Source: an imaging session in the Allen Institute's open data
# Layer 5 cells trade the scenes they answer while a mouse runs through the same film

A pyramidal cell in layer 5 of visual cortex fires strongly 25 seconds into a film, showing after showing. Ten minutes later it has largely dropped that scene and fires at 44 seconds instead. Another cell, 360 µm away, has just given up the scene at 44 seconds. Across the population in this session, a third of all recurring responses grew or shrank on one common schedule, while the total amount of activity hardly moved.

This looks like learning, but much of it probably is not. The change partly undid itself, then returned, and it kept step with the way the mouse was running. The session held a second surprise. The shallowest of these cells were nearly twice as active when the mouse slowed down, whereas cells a few tens of micrometres below them were, on average, indifferent to speed.

## The cells and the experiment

Layer 5 is a main output of the cortex. Its pyramidal cells gather input near the cell body and along an apical dendrite that rises towards the brain's surface. Some project to other cortical areas and the striatum, others to the midbrain and brainstem. The Rbp4-Cre line used here labels both broad classes (shown in somatosensory cortex by Liu et al., 2024, eLife, PMC11469677).

In a four-month-old female mouse, these cells made GCaMP6f, a protein that brightens with calcium. A two-photon microscope followed a 400 µm square of primary visual cortex for 77 minutes, about 9.5 times a second. It yielded 126 distinct active cells: 27 at a recorded depth of 310 µm, 39 at 346 µm and 60 at 370 µm. Cell bodies were scarce at 280 µm, so the sample probably lies at the upper edge of layer 5. A "transient" below means one clear flash of calcium, most likely a burst of spikes. Isolated spikes will often have been missed.

The head-fixed mouse had no task and no reward. It watched 26 minutes of film clips shown once each, then one 81-second film 20 times in a row, then 24 more minutes of clips shown once. It ran almost without pause, exceeding 5 cm/s for 98.5% of the time, with a median of 30 cm/s and a total of about 1.5 km. Everything here therefore describes cortex in a moving animal. All measurements come from this one session, and results from other work are marked as such.

## 1. Each cell marks a few moments of the film

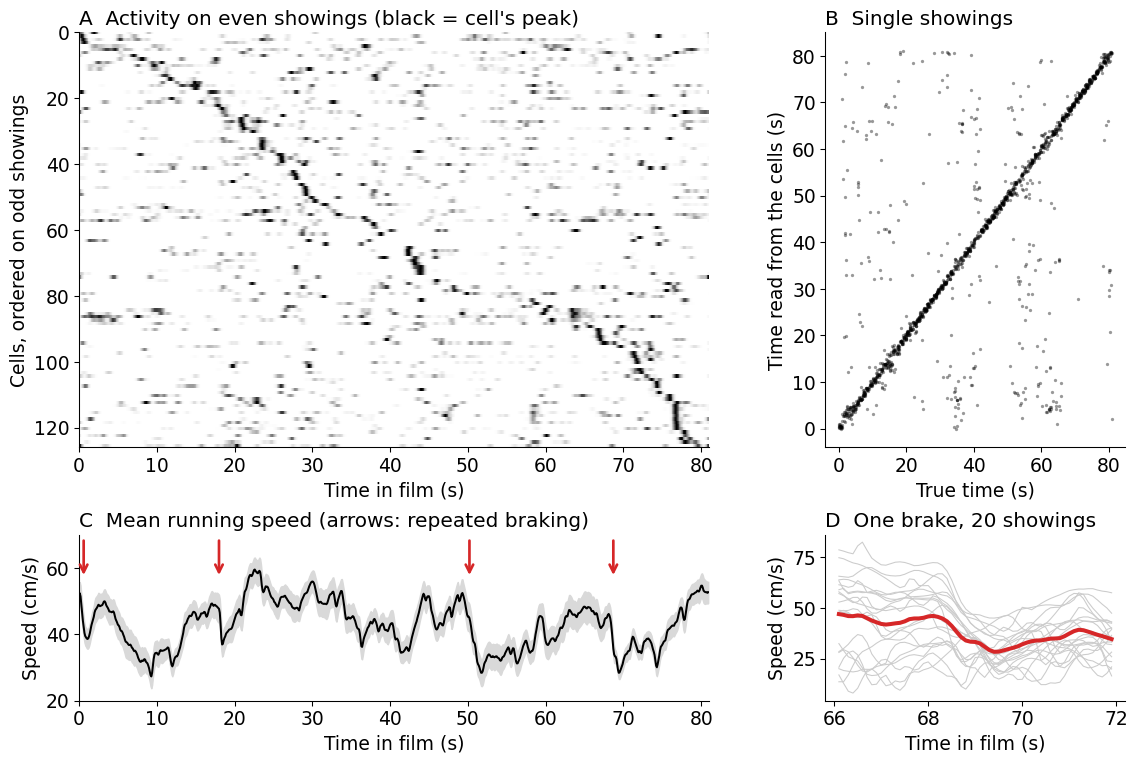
The cells were quiet most of the time. The median cell produced two transients a minute, and in an average second of the repeated film only 9 of the 126 were active. Yet 121 were tied to the film more closely than chance allows (p < 0.01), and together they covered it in a sequence that held on separate showings (panel A).

A typical cell had three or four "moments", points in the film at which it fired on at least five showings. There were 566 such moments in 109 cells. The typical one drew a transient on 45% of showings, and 61 did so on at least 90%. The more dependable responses varied in timing by about 0.16 s. Although a single cell's activity correlated only modestly between two showings (median r = 0.22), the population identified the exact second of a held-out showing 69% of the time, against 1.2% by chance (panel B).

Repetition did not tire the cells. They averaged 2.6 transients a minute in the first five showings, 2.7 in the last five and 2.4 during the clips shown once. Sparse responses to natural films are standard in visual cortex. They probably arise because a cell bursts only when the patch of scene it monitors closely matches the features it prefers.

## 2. Cells gain some moments and lose others, on a shared schedule

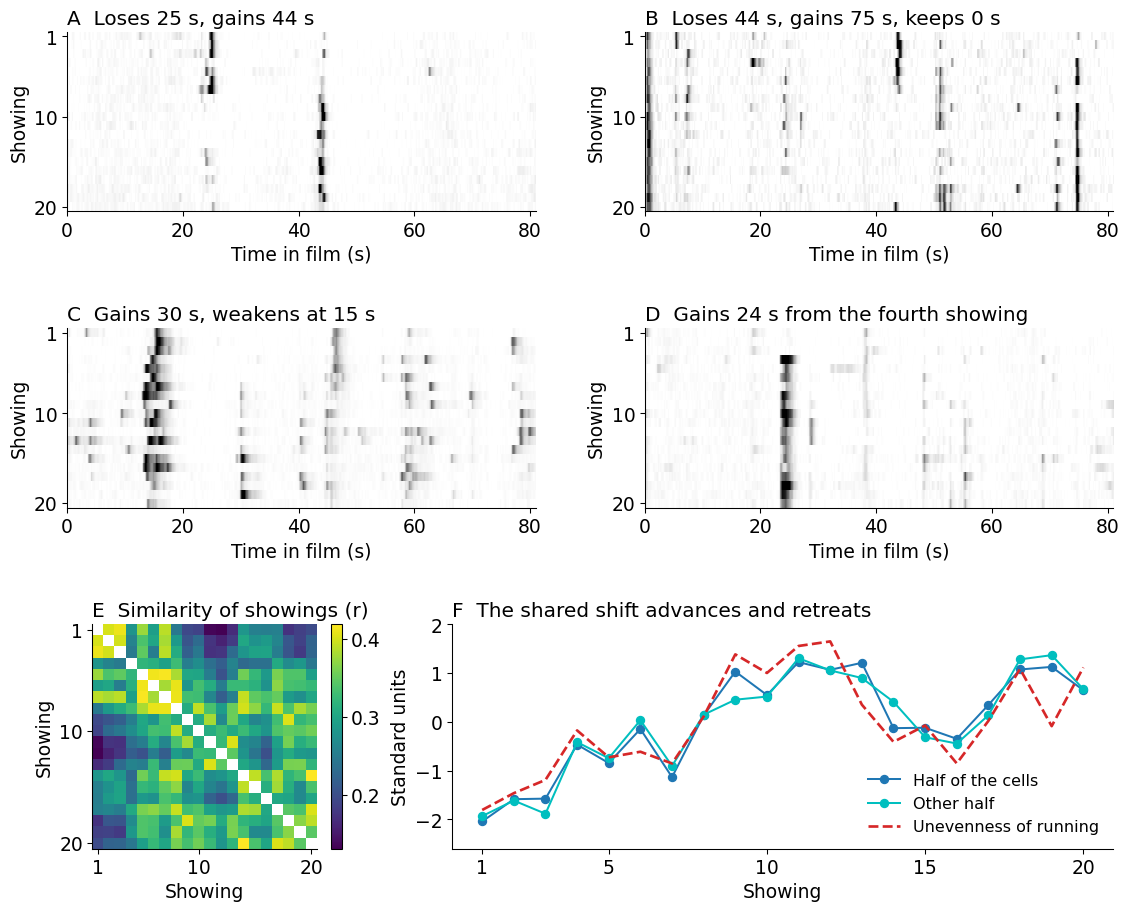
Panels A to D show four chosen cells, with one row per showing and activity in black. Their responses come and go, and many other cells changed at the same times. A single shared time course, called the shift here, accounted for 16.5% of the showing-to-showing variation in response size, against 9% if each cell changed on its own schedule. Two random halves of the population traced almost the same course (r = 0.97, panel F).

Of the 566 moments, 104 grew with the shift and 85 shrank, where slow but unrelated changes would give about 50 in all. The changes were large. On showings not used to pick them, growing responses went from appearing 40% of the time to 75% between the two ends of the shift. Shrinking ones fell from 71% to 25%. Gains and losses nearly cancelled, leaving 2.6 transients a minute at one end and 2.7 at the other.

The cells did not simply become more or less excitable. Of 91 cells with several moments, 38 gained at one and lost at another, about as many as if the gains and losses had been dealt out at random. Two changing moments of the same cell moved in the same direction only 52% of the time. Nor did whole scenes become more or less effective, since two cells answering the same moment agreed only 51% of the time. What changed was the match between a particular cell and a particular scene.

A downstream circuit could notice. Patterns taken from five showings identified the second of film 59–64% of the time at their own end of the shift, but only 40% at the other end. Both ends described the film about equally well, with partly different cells.

The microscope's focus did creep, altering how far resting cells outshone their surroundings by a median of 25% across the repeats. But focus should scale all of a cell's responses together, and it crept steadily in one direction. The 52 cells with the steadiest brightness showed the same shift as the rest (r = 0.96). In cells seen at two depths, 34 of 37 changes had the same sign in both views. The changes were also about 13 times larger in the cell body than in the tissue around it.

In other work, layer 2/3 cells changed their separate responses to a film largely independently of one another over weeks (Xia et al., 2021, Nature Communications, PMC8397750). These layer 5 cells did something similar within minutes. The probable cause is a common influence on what reaches the cells, and its time course offers a clue.

## 3. The shift partly reverses, in step with the style of running

The population did not move steadily away from where it began (panel E). The first three showings resembled one another at r = 0.40. Their resemblance to showings 11–13 fell to 0.17, recovered to 0.27 for showings 15–17, and fell again to 0.20 for the last three.

The mouse's running followed the same course. At first it kept an even pace, with a standard deviation of 5–8 cm/s within a showing. By showings 9–12 it alternated sprints with slow spells, and that figure reached 19–22 cm/s. It then settled, and later became uneven again. The shift followed this unevenness at r = 0.88, or 0.84 with the steady effect of time removed. It followed mean speed less well (0.59), and it remained after allowing for the speed at each moment.

Three things limit this reading. Unevenness was the best of several descriptions of running, compared on only 20 showings. A steady trend with time remained after allowing for it (r = 0.65), so some lasting change is possible. And the shift also wavered within showings, with the two halves of the population agreeing over nine-second stretches (r = 0.42), yet these quick swings followed neither speed (−0.06) nor unevenness (0.03). Running seems to accompany the cause without being the cause.

Responses moved in time as well. Of 187 dependable moments, 52 changed their timing with the shift, where about a dozen would by chance. Some came earlier and others later, typically by about 0.3 s from one end to the other.

My best guess is that the eye's resting position changed. A small displacement would give each cell a slightly different patch of the film. It would gain some scenes, lose others and meet moving objects earlier or later, with no change in its overall rate. Head-fixed mice are known to move their eyes when they attempt head turns (Zahler et al., 2021, eLife, PMC8747496). However, cells answering the same moment hardly agreed in their changes of timing, and no eye measurements were available. Arousal acting differently on different inputs remains a rival, and behavioural state is known to contribute to apparent drift in visual cortex (Sadeh and Clopath, 2022, eLife, PMC9481246).

## 4. The uppermost cells favour slow running

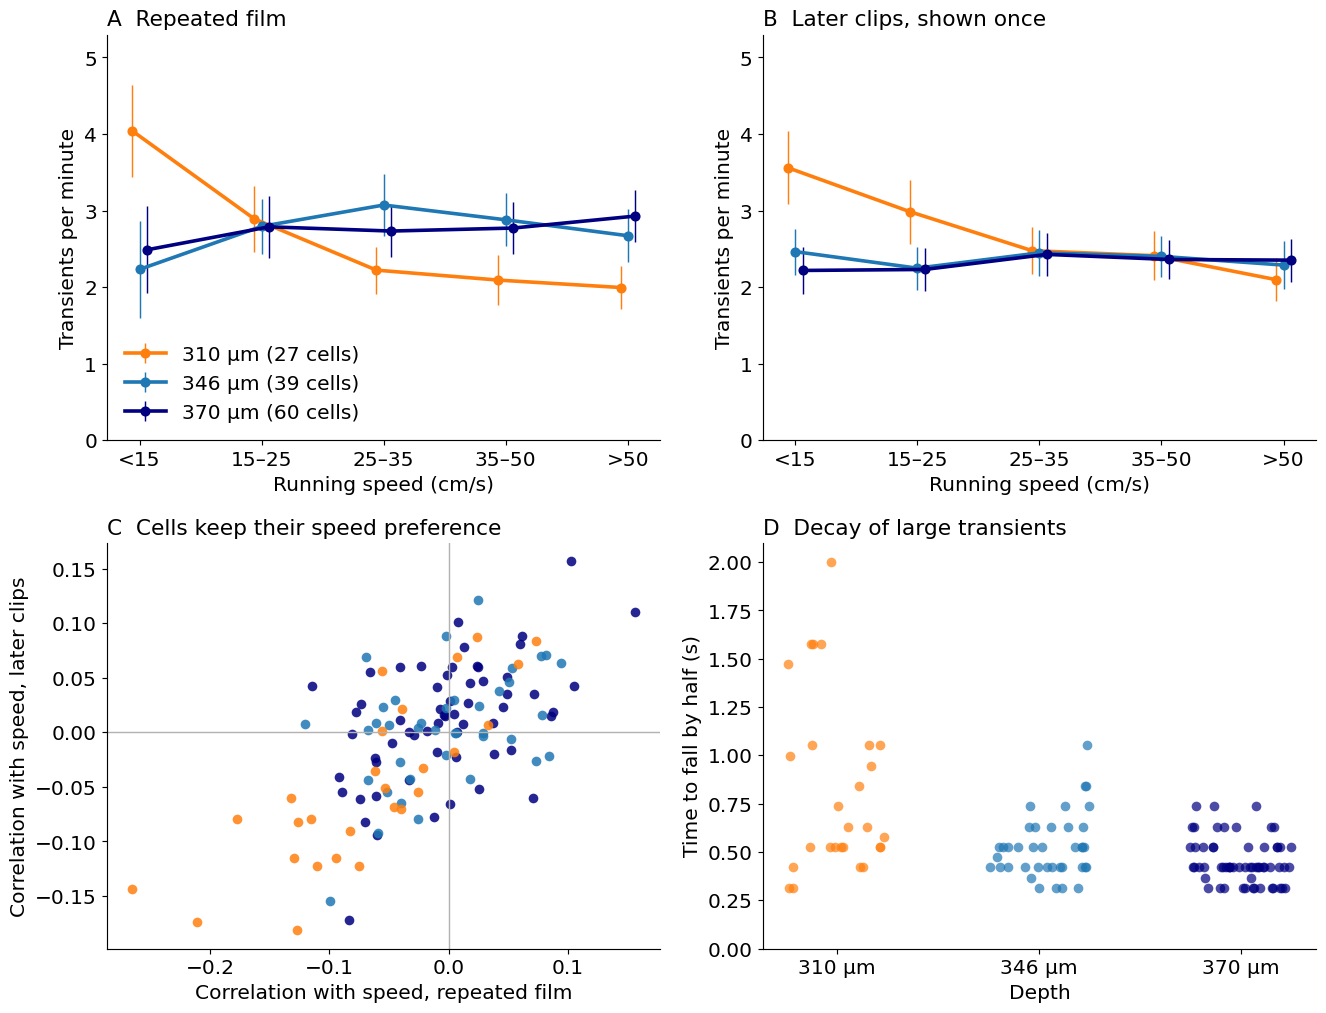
Running is generally reported to raise activity in mouse visual cortex. Here, within a nearly continuous run, extra speed did little for the deeper cells and quietened the shallow ones. During the repeated film, cells at 310 µm averaged 4.0 transients a minute below 15 cm/s and 2.0 above 50 cm/s. The deeper cells averaged 2.4 and 2.8 (panel A, with standard errors across cells).

Only about a minute of that film was spent at the lowest speeds, but the later clips supplied more than four minutes and gave the same result. The shallow cells fell from 3.6 to 2.1 transients a minute, while the deeper ones stayed at 2.3 (panel B). Individual cells kept their preference across the two sets of films (r = 0.65, panel C).

With film content and slow change allowed for, a third to a half of the 27 shallow cells reliably preferred slow running, depending on how activity is counted, and at most two preferred fast. Among the deeper cells, no more than about one in ten leaned each way. Speed was still a minor influence, explaining at most 7% of any cell's remaining variation. The depth difference was absent in the opening clips, when the mouse held a narrow range of speeds.

Movement of the brain is an unlikely explanation. Shallow cells were only about 4% brighter at rest during slow running, and the effect survived among their larger transients alone. Two slow-preferring cells that were clearly visible at two depths showed the same preference at both.

The top of layer 5 may therefore hold cells that receive more inhibition, or less excitation, as the animal speeds up. That is a guess, resting on a single imaging plane. They could equally prefer some posture or eye position that goes with slowing down.

## 5. Long calcium signals mark cells filled with indicator

In most cells a large transient fell to half its height in about half a second. In 11 cells it took roughly one to two seconds, and 10 of these lay at 310 µm (panel D above). They made up 37% of that tier. Bigger events were not the reason: for transients of matched size, the fall took two and a half times as long in these cells as in the others.

These cells also looked different. GCaMP6f normally stays out of the nucleus, so a cell cut through its middle appears as a ring. Every cell with long signals had a bright, filled centre instead, as did only a quarter of the others. Decay followed this filling (rank correlation 0.59) more closely than it followed resting brightness (0.41).

The likeliest cause is too much indicator, which holds on to calcium and so prolongs each flash. In other work, filled nuclei go with poor cell health, and higher indicator levels with slower signals (Dana et al., 2014, PLoS One, PMC4177405). Allowing for filling and for brightness against the surroundings cut the shallow cells' extra decay time from 67% to 20%. Longer bursts could account for the remainder, but the long signals are poor evidence for a distinct cell type.

The preference for slow running did not depend on these cells. Without them, the shallow tier still fell from 4.2 to 2.2 transients a minute between slow and fast running. However, two thirds of that tier had filled centres, and the fall was smaller in the nine cells that did not (2.6 to 1.7), so indicator load may contribute.

## 6. Cells fluctuate almost independently, apart from a few small groups

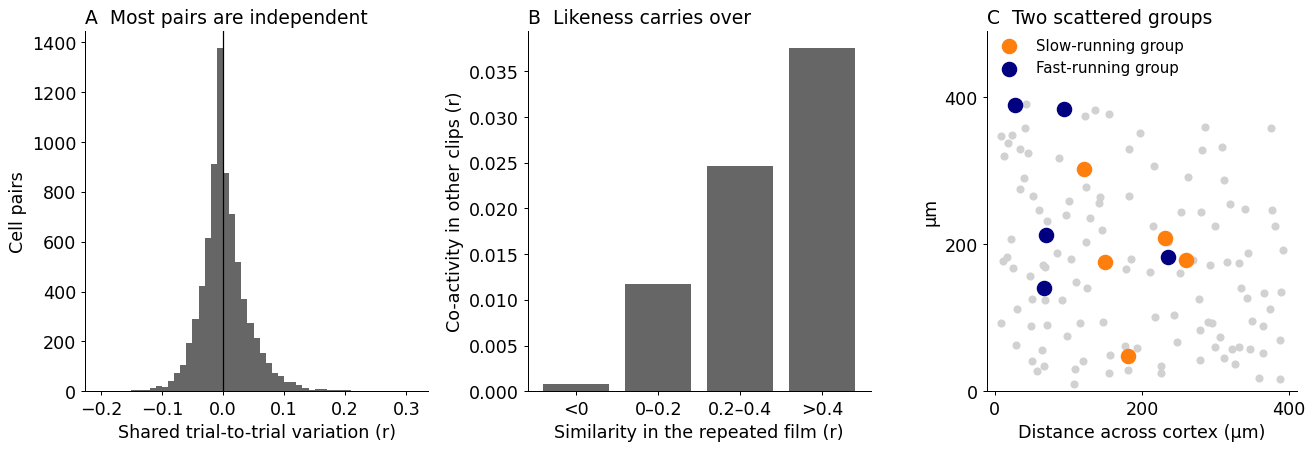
When one cell fired more than usual for a given scene, its neighbours generally did not. Across 7,625 pairs, this shared trial-to-trial variation averaged r = 0.003, and fewer than 1% of pairs exceeded 0.2 (panel A). Distance between cells made almost no difference. The shift does not contradict this, because it pushes a pair together at some moments and apart at others. An average over the film hides it almost completely.

Cells that liked the same moments were also somewhat more active together in entirely different clips. Their correlation there averaged 0.038 for the most alike pairs and 0.001 for the least alike (panel B), as expected if they share some visual inputs.

Several small groups were active together during the clips shown once. Two groups of five held together best in the repeated film, sharing trial-to-trial variation at 0.15 and 0.14, where random sets of five almost never passed 0.06. A third reached 0.10, and the rest fell apart. Of the two strongest, one had four members in the uppermost tier and leaned towards slow running. The other lay entirely deeper and leaned towards fast running. Allowing for speed and the shift left both at about 0.12, and the two groups barely covaried (−0.02). Members lay up to 290 µm apart, scattered among unrelated cells (panel C).

The cells of such a group could be connected to each other or driven by a common source. The general independence may owe something to the constant running. In other work, locomotion and acetylcholine both reduced correlations among layer 5 cells (Yogesh and Keller, 2024, eLife, PMC11281783). Sparse firing and missed spikes also make correlations look small.

## 7. The film steers the running

The mouse had nothing to earn, yet its speed followed the film (first figure, panels C and D). Its average speed profile on odd showings matched that on even showings at r = 0.80. Position in the film predicted 13% of the variation in speed within a held-out showing.

At four points the mouse slowed by an average of 10–14 cm/s within a second, and each slowing occurred on 15 to 19 of the 20 showings. The brake near 69 s did not habituate, measuring 13 cm/s in the first five showings and 14 in the last five. The brake at the film's restart grew from 4 to 14 cm/s. The one near 18 s appeared only on the third showing and later faded to 5 cm/s.

Sudden motion or looming in the picture could trigger such braking through the midbrain, which some layer 5 cells contact. Nothing here shows that the recorded cells issue the command. Their strongest collective burst, near 77 s, came while the mouse was speeding up. The result does mean that part of a cell's apparent response to a film can be a response to the movement that film provokes.

## What remains open

The apical dendrites gave only a glimpse. Two cells had a presumed trunk 90 µm above the cell body, recognised partly by shared activity, and 93% and 99% of trunk transients coincided with one in the cell body. Only a quarter to a third of cell-body transients, mostly the larger ones, were detected in the noisier trunk. This fits the strong but lopsided coupling reported for these cells elsewhere (Francioni et al., 2019, eLife, PMC6974354). Recordings at 20–35 µm, where the dendritic tufts lie, were too dim and too contaminated by screen light to interpret.

Activity without a film was recorded for only about seven seconds at each end of the session, and the two ends disagree. After the last clip the population produced 11 transients, against a typical 37 in the same time during films. Before the first clip, just as imaging began, it produced about the usual number. How active these cells are without a film is therefore unsettled.

The main question is whether the cells changed their preferences or the eye changed its view. If the eye is responsible, comparing showings at matched eye position should remove most of the trading of scenes. Whatever remained would be a better candidate for real plasticity in layer 5.

